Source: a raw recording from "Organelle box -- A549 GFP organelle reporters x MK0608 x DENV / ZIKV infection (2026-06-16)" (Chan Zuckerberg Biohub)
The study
Live human lung adenocarcinoma cells (A549) carrying a GFP organelle marker and an mCherry virus reporter are imaged with or without dengue or Zika virus, and with MK-0608, described as an inhibitor of viral genome replication, or its solvent DMSO.

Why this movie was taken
It is one of 16 fields of the dengue plus 30 uM MK-0608 condition with this marker, collected for comparison with dengue plus DMSO and with uninfected wells given drug or DMSO. Fields of one well may overlap and are not independent replicates. Top left: GFP-TOMM20 (mitochondrial outer membrane), maximum projection that may miss part of the cell depth. Top right: label-free phase, one plane. Bottom left: mCherry pAL40, a dengue infection sensor; from general knowledge, such sensors are anchored in the endoplasmic reticulum and move to the nucleus when cut by the viral protease. Bottom right: merge, GFP green, mCherry magenta. Spinning-disk confocal, 0.353 µm per pixel. Four frames at 0, 6, 12 and 18 h after the first, which was a few hours after virus addition; virus dose is not given. Fixed contrast, gamma 0.7, bright parts may saturate; no bleaching, drift or focus correction. Cells may move, divide or detach unseen between frames.

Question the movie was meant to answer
With the drug present, do the sensor's distribution, the mitochondria or the cells change over 18 h, and if so, when and in which cells?

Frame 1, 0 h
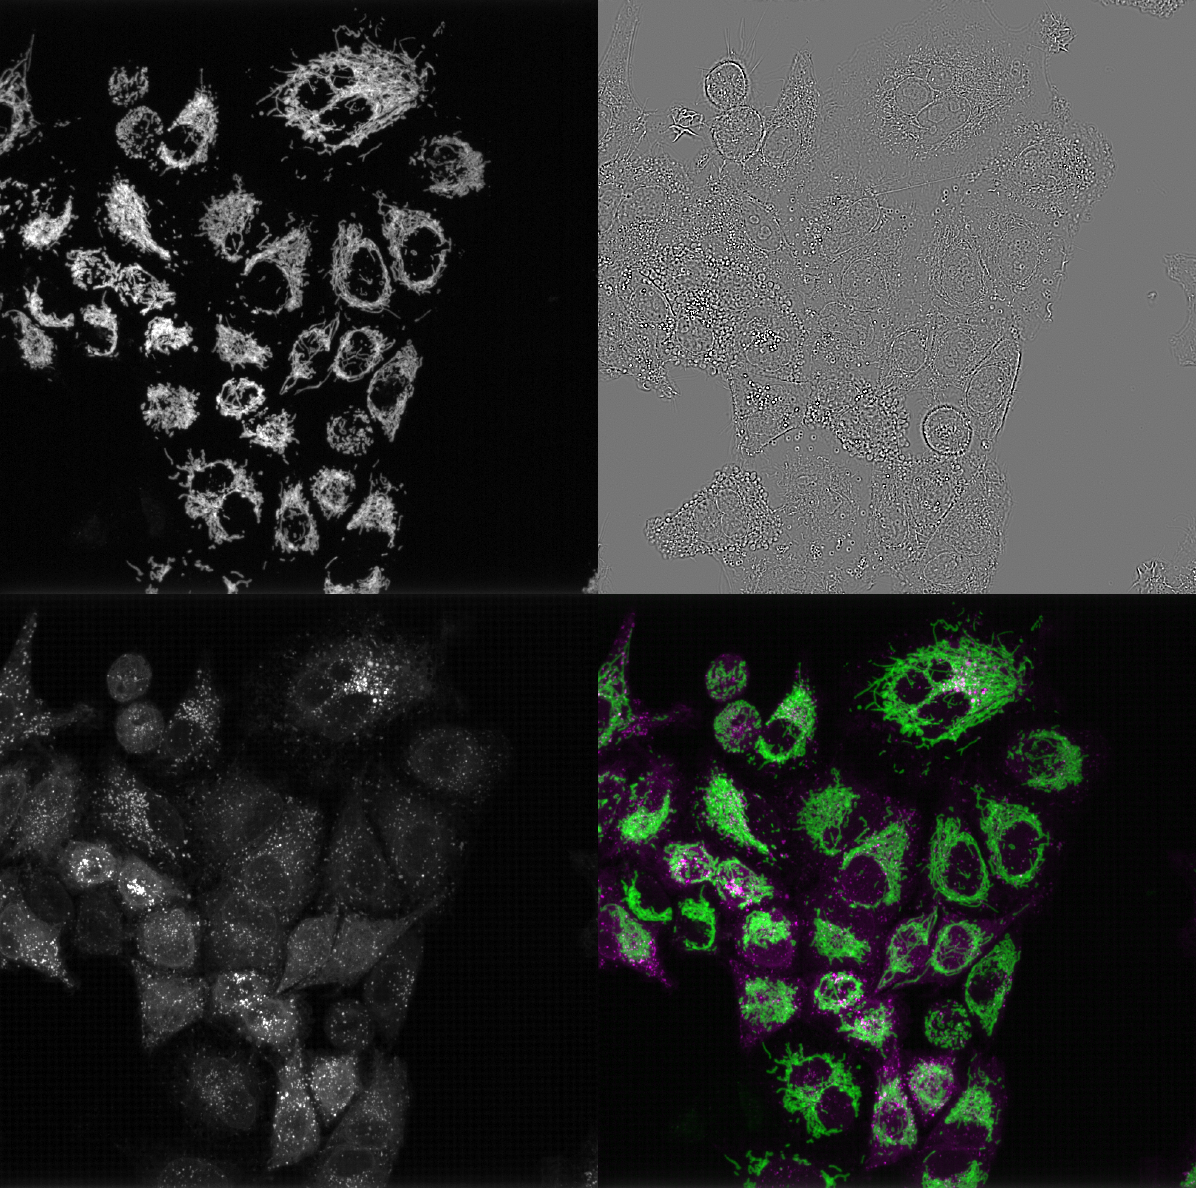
These A549 cells, an epithelial-type lung cancer line, are a host for dengue virus. In other work, the viral RNA is translated at the endoplasmic reticulum into a polyprotein that the viral NS2B-NS3 protease helps cut, and the RNA is then copied on remodelled ER membranes. MK-0608 should block that copying, so little protease should build up and most pAL40 should stay uncut and outside the nucleus. Dengue proteins have also been reported to alter mitochondrial shape, which TOMM20 could reveal.

At this first time point the cells form a mostly attached island and show no clear sign of infection. Most keep dense, tubular mitochondria packed around the nucleus, and one very large cell, with several nucleus-sized gaps in its network, is probably multinucleate. Three rounded cells, two of them adjacent, hold shorter, scattered mitochondria; they are probably in or near division, though rounding from stress is possible. pAL40 is a weak haze plus puncta, often clustered beside the nucleus, perhaps sensor in lysosomes or aggregates. Its level varies between cells, and in a few the haze extends over the nuclear area, but no nucleus stands out clearly as a bright, filled disc. Many cells, especially on one side of the island, are full of refractile granules, probably lipid droplets or vesicles, which gives a baseline for later change.

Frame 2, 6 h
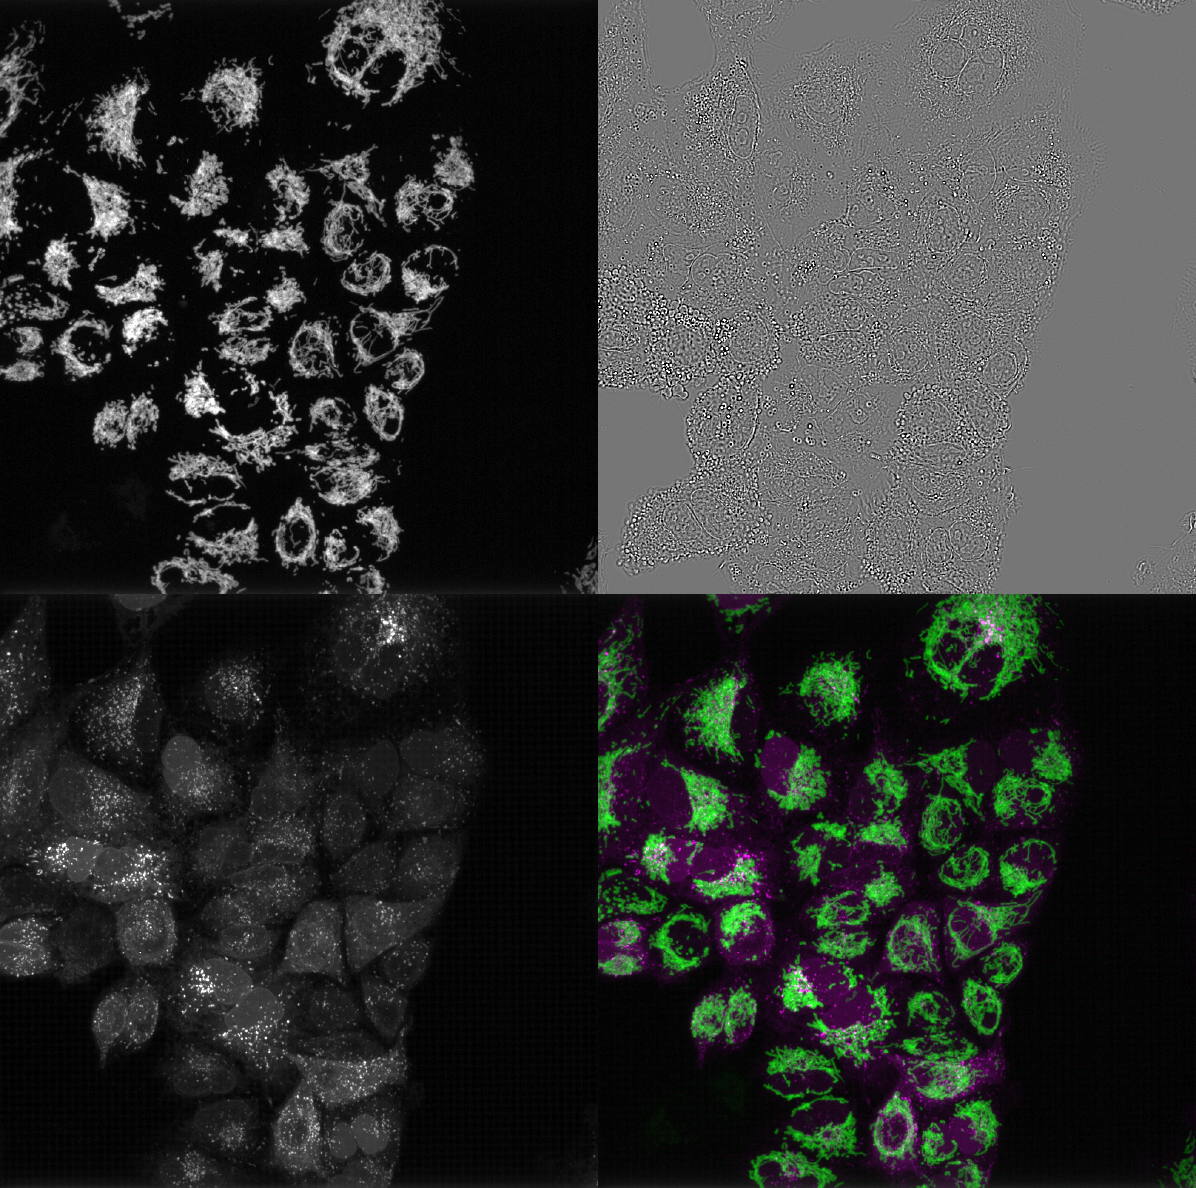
PAL40 has begun to fill nuclei in a minority of cells, roughly 8 of the 39 nuclei that could be judged: smooth, evenly filled nuclei stand out in one cell of the upper island, in the adjacent puncta-rich cells on its left, in two touching nuclei of the puncta-rich central group and in a small pair low in the island. Some sensor has therefore probably been cut and entered the nucleus. Uninfected wells given the same drug show no such nuclei over the same period, so leakage or a drug effect on the sensor is unlikely. A related ER-anchored sensor began to move about 8 h after dengue infection in other cells (PMC9640912), so this onset is plausible. Protease translated from incoming genomes could do this before the drug-sensitive copying step, as could incomplete inhibition. The signal is still modest, and most cells keep their cytoplasmic haze, dim nuclei and puncta.

The island looks more crowded and none of the earlier rounded cells remains, while close pairs of small cells have appeared, so division probably continues, though migration may contribute. Mitochondria remain mostly tubular; one cell at the left edge has short fragments. The multinucleate cell, now partly out of view, keeps its network and puncta cluster, and granule-rich cells persist without obvious widespread death.

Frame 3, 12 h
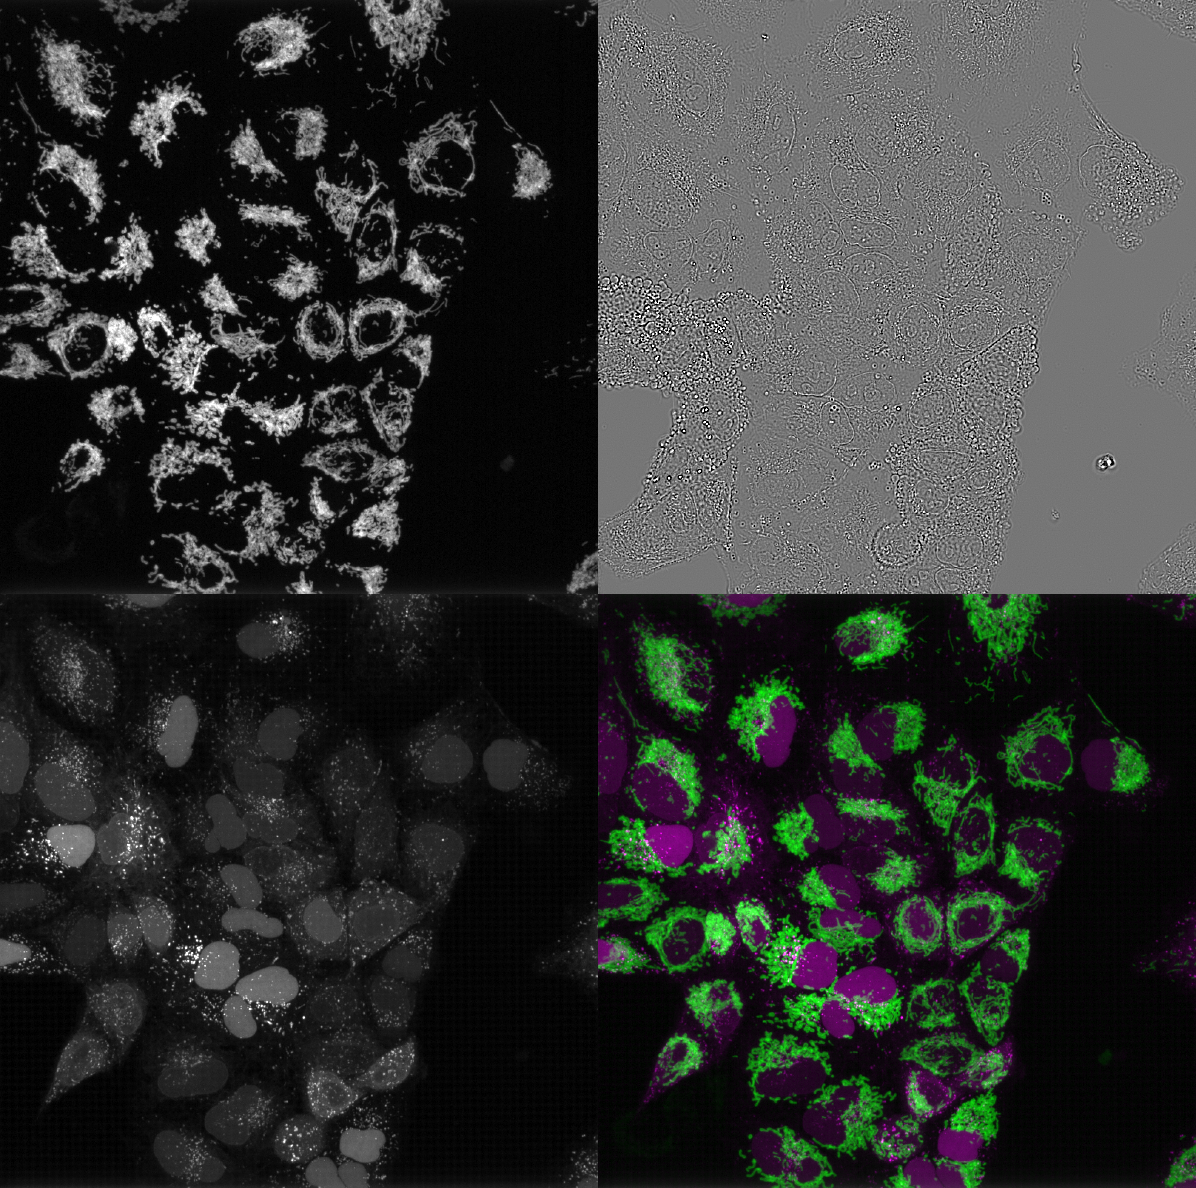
PAL40 has now shifted into the nucleus in most cells: in about 32 of 45 nuclei it is more than twice as strong as the haze around them, against about one in five at 6 h. Viral protease has most likely cut it, and the freed mCherry is accumulating there. The brightest nuclei lie in the central cluster, in one puncta-rich left-hand cell and at the left edge, while many others, including most of the upper island, are filled evenly but faintly, as if cutting began later or the cells hold less sensor. The cytoplasmic haze has fallen by about a third, which supports relocation. Some cells still lag; two near the lower free edge keep strong haze around darker nuclei, which argues against focus alone. Uninfected cells given the drug show no such filling, so the shift depends on infection, and drug-treated cells still make some protease through incomplete inhibition or translation of incoming genomes.

Three bright nuclei now sit in the central cluster where two were filled before.

Mitochondria in the brightest cells are thick, short and one-sided, but cells of this puncta-rich group already had thick, short forms at 0 h and uninfected cells show them too, so they are not evidence of viral remodelling. One cell outside the island, its nucleus filled, trails a long process, suggesting migration. A rounded cell low in the island has sensor spread evenly through it, as expected if it is in mitosis with its nuclear envelope open, though stress is possible.

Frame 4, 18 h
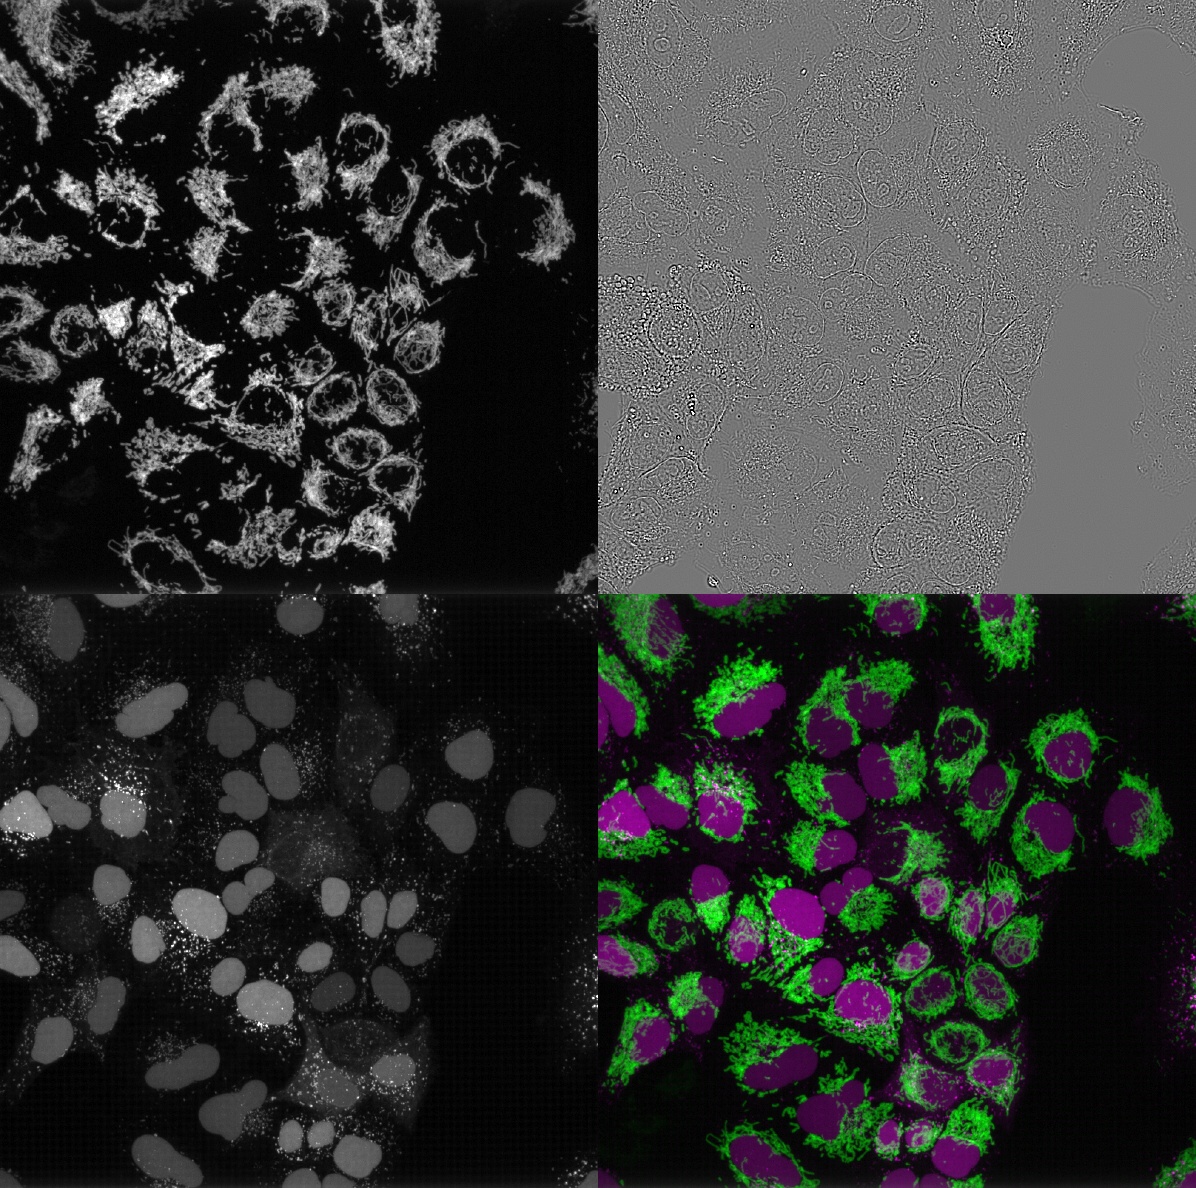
PAL40 now fills nearly every nucleus, about 45 of 49, and the nuclei have brightened further while the haze around the mitochondria has dropped to a little over a third of its 0 h level. The cells lagging at 12 h have followed: the two near the lower free edge now have filled nuclei but still keep some haze, as expected part-way through cutting. Three cells, two in the upper-middle island and one at the lower right, keep haze but unfilled nuclei, so they still hold sensor that has not been released. A ring-shaped cell at the left is also dim, but a cell in that place was among the dimmest from the start, so it may simply carry little sensor. Uninfected cells given the drug keep their haze and dim nuclei to 18 h, so infection, most likely through viral protease, drives this shift and the drug has not prevented it. In a field infected without drug, nuclei were already brightly filled almost throughout at 12 h, which fits a delay by the drug, although few fields were compared.

Mitochondria mostly remain tubular. The small cells at the right edge have filled nuclei yet keep filamentous networks, so sensor release does not require an obvious change in mitochondrial shape here.

Two small, adjacent filled nuclei lie where the rounded cell was, so it probably divided. The outlying cell has spread beside the island, and no widespread death is visible.

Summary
Dengue RNA entering A549 cells is known to be translated at the endoplasmic reticulum, yielding a protease that can cut pAL40 and free its mCherry to enter the nucleus. MK-0608 should block later RNA copying and limit that protease. At 0 h pAL40 was haze and puncta, without bright filled nuclei. By 6 h modest, smooth nuclear signal marked about one nucleus in five. By 12 h about 32 of 45 nuclei were filled, many of them faintly and most brightly in the central cluster and at the left. By 18 h about 45 of 49 were filled and the haze around the mitochondria had fallen by more than half. Total sensor signal in the field rose by about half as cells multiplied, so continued synthesis adds to relocation. Three cells kept haze and unfilled nuclei. Mitochondria stayed mainly tubular; thick, short forms in the central cluster were there from 0 h. The island became more crowded, and a cell rounded at 12 h was probably replaced by two daughters by 18 h. No widespread death was visible.

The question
With drug present, the sensor does change: compare 0 h with 6 h for the onset in a minority, 12 h for the majority and 18 h for nearly all cells. Laggards at 12 h that fill by 18 h argue against focus alone. Mitochondria and cell health do not change in a way that follows the sensor; filled-nucleus cells at the right edge retain filaments at 18 h, and thick, short forms also occur in uninfected wells. This field alone cannot assign the cause, but the other wells help. Uninfected cells with drug or DMSO kept haze and dim nuclei for 18 h, so the shift depends on infection and is most likely protease cutting. A dengue plus DMSO field filled sooner and more brightly by 12 h, whereas a second drug field was slower still, which fits a delay by MK-0608 rather than a block. In other work this nucleoside inhibits several flaviviruses at half-maximal doses of 5 to 15 µM (PMC4862633), so incomplete inhibition at 30 µM is plausible. Too few fields were compared to give the size of the delay, and viral RNA was not measured. Six-hour gaps prevent reliable tracking of most cells.

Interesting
Three cells at 18 h, two in the upper-middle island and one at the lower right, still have sensor haze and unfilled nuclei among converted neighbours. They may be uninfected, infected late or held by the drug at low protease. That they lag is clear; the reason is not. The lower-right one lies in a granule-rich area, but its neighbours there have filled nuclei, so lipid content is a poor explanation. Viral RNA staining and tracking would separate these options.

Perinuclear puncta persist at 18 h beside filled nuclei, although the haze has faded. Uninfected cells have similar puncta, so they are not made by infection; they may be lysosomal mCherry or aggregates that the protease cannot reach. The persistence is clear, the identity is not. LAMP1 and ER markers, plus a cleavage-site mutant, would help.

The rounded cell at 12 h had sensor spread evenly through it, and the two small nuclei in its place at 18 h are both filled. Freed sensor may have been inherited and reimported after mitosis, so some positive cells need not be new infections. Confidence is moderate for division and low to moderate for inheritance. Imaging every 10 minutes with a DNA marker would separate inheritance from fresh cleavage.

